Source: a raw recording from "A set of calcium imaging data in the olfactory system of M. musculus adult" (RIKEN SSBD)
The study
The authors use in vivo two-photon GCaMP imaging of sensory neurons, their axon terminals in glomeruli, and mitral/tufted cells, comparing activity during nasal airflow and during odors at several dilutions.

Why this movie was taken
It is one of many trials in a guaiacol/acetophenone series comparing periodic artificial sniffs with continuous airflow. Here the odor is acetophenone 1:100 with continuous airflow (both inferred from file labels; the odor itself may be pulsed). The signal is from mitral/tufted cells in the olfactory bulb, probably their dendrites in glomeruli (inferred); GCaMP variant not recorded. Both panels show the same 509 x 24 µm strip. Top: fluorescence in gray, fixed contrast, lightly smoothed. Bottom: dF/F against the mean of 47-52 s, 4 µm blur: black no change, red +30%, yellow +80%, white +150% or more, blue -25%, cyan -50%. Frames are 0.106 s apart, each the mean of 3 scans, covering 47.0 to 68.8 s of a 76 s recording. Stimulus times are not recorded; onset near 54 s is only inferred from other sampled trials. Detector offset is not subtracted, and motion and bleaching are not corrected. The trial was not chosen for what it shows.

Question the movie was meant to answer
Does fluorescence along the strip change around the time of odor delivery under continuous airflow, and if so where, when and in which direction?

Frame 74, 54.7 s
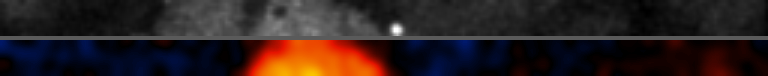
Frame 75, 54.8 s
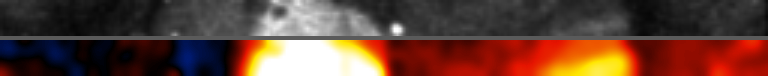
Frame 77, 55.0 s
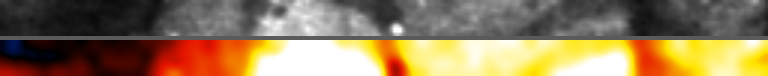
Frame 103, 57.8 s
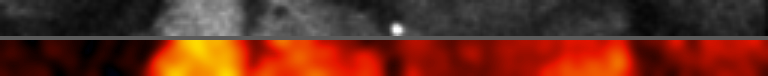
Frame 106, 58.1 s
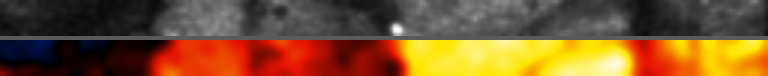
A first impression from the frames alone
The first and strongest responder switches to long-lasting suppression while odor waves continue elsewhere. Seen: this patch rises first (about 45% at 54.7 s, above 150% at onset). Its peaks then shrink cycle by cycle to about 15-20% at 59.1 s and baseline by 60.3 s. It sinks to about 27% below baseline and returns only around 67.5 s, while the second patch and broad neuropil still peak near 95-105% at 60.4 s. Because the detector offset is not subtracted, the true fractional drop may be larger. Established: adaptation or loss of added drive alone returns calcium toward rest, so going below rest needs inhibition, after-hyperpolarization or less resting input. Inference: one glomerulus changes the sign of its response to the same odor within about 6 s, so a single averaged response would misclassify it. It may signal onset strongly and then be removed from the odor pattern.

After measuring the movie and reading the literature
Strong odor excites, then silences, one glomerulus
In three of three trials from one bulb field, one odor-processing unit responded first to a strong odor, faded over about ten odor waves, and then stayed below its resting level for about six seconds or more after the waves ended.

What cannot be tested comes first: the movies show mitral/tufted calcium only, so they do not identify why activity falls. All six movies show the same field, presumably one animal.

One glomerulus-sized patch (G2) responds first to acetophenone 1:100 in three of three trials, though its lead over the next region is below one frame. Its peaks then fade over ten odor waves, from about 148% (clipped) to 46, 18, 2 and -1%, while neuropil peaks stay near 100%. Afterwards it lies 26-33% below baseline in three of three trials, recovering by about 67.5 s in the two continuous trials and not by the end of the periodic one. Stable position and the confinement to the patch argue against movement, and recovery against bleaching.

The first reader's timing needs narrowing. While waves continue only the troughs fall below baseline, to -16% in the last second and a half; the mean at 59.0-60.2 s is -0.5%. The deep, lasting phase begins as the train ends. This is strong decline followed by post-odor silencing, not a clear change of sign to a continuing odor. Guaiacol 1:1000 gives no such sequence in three of three trials: G2 stays raised, falling below baseline only late.

The post-odor state is more than a lower level. Fluctuations shrink beyond the fall in mean in two of two continuous trials. In the single periodic acetophenone trial, airflow-locked amplitude in all six bins over G2 is 1-6% of its earlier value at 65-69 s, at noise, against none of 23 other bins below 15%. After guaiacol it is 7-10%, above noise, against none of 24 others. These bins sample one patch.

Several measurements limit the reading. Just after acetophenone, five neuropil bins also keep only 12-14%. G2 responded moderately to guaiacol yet lost its rhythm, while stronger responders kept 72-89%. Continuous guaiacol trials show little loss of fluctuations. Response size alone therefore does not explain the loss.

I infer missing excitatory input, at about 55%, because suppressed mitral/tufted calcium nearly always came with suppressed glutamate in Moran et al.. Circuit inhibition, about 30%, is a serious rival, supported by adaptation added in the bulb.

The main finding is a new case of a known kind. The possible remainder is glomerulus-specific loss of clean-airflow following after odor, seen once per odor and not found in the passages I read. The probable source paper could not be read and its Figure 8 supplement may plot these traces. Replicate periodic trials with sensory-terminal imaging would decide.

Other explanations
1. Bulb-circuit inhibition, including presynaptic GABA-B/dopamine (about 30%). For: output adapts more than input and some output glomeruli reverse polarity; G2 loses airflow locking after guaiacol although its response was moderate. Against: lasts about 6 s after the visible neighbours fall, and glutamate data. Untested here; presynaptic inhibition is not separable from silent receptor neurons.
2. Mitral/tufted after-hyperpolarisation or calcium undershoot (about 10%). For: follows a strong response; a calcium floor could also hide a surviving rhythm in 124. Against: neuropil with longer responses dips about 5% in 122 and 14% in 124; in 128 locking is already reduced while mean calcium is +17% to +7%.
3. Direct receptor inhibition by lingering odor (about 4%). Against: first effect is excitation. Odor clearance was not measured.
4. Motion, focus, bleaching or processing (about 1%): checks. Averaging 3 scans (0.106 s) still samples the 0.6 s cycle; the reference period shifts the percentage but cannot create a rise-then-loss or remove the rhythm, and the drop reproduces in linearised gray. The clip at 68.8 s hides recovery in trials 124 and 128.
The reader's logic (inhibition, after-hyperpolarisation OR less resting input) holds; a sign switch to the ongoing odor does not.

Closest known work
Nearest opened: PMC8059884, Moran et al. 2021 (passages). Same: artificial inhalation, M/T glomeruli, adapting, suppressive and biphasic (3.5% of pairs) responses, more adaptation at high concentration, suppressed calcium with glutamate below baseline, OSN adaptation suggested. Left as new: suppression lasting about 6 s or more after odor and glomerulus-specific loss of clean-airflow locking; I found no passage on these, and their suppression window ended 0.5 s after offset.
PMC8474650 (opened, passages): output adapts more than input; 18/500 output glomeruli reverse polarity over repeated presentations, typically slow first rise; 2/500 off-excitation then suppression. Differs in time scale and first response.
PMC7378796 (opened, passages): airflow locking of OSNs and M/T cells; no odor-induced loss found.
PMC3610170 (opened, passages): sniff-by-sniff habituation; no such silencing found.
PMC6597857 (opened, passages): inhalation-linked suppression is sparse and depends on baseline activity.
PMC4672005 (opened, passages): M/T adaptation resembles lower concentration.
PMC4585128 (not opened, abstract): habituation reflects reduced peripheral input.

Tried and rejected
Tests needed: repeat trials (done, 3 of 3), other odor (done, 0 of 3), position stability (done), locking along the whole strip with off-frequency null (done), local-mean normalisation (done), fluctuation SD over shifted windows (done). Not possible: input imaging, drugs, structural focus marker, second animal, odor-free trial, stimulus times.
Rejected or narrowed: sustained suppression during the waves; a secure first place (lead is below one frame); 'complete' locking loss in both odors (complete to noise only after acetophenone; residual after guaiacol); adaptation scaling with response size (124: retention falls with peak, rho -0.65; 128: rho 0.07; bins not independent). A common absolute floor in three trials (0.070, 0.071, 0.067 gray) depends on unknown black level and is only suggestive. Continuous trials have no 0.6 s locking to lose, and guaiacol continuous trials show little fluctuation loss (SD 4.2/2.9 to 3.1 and 4.2/3.3 to 3.4), which goes against a general loss after guaiacol. Gray minimum was -54% against -30% in the color panel; the conservative color value is used. Last search refused.

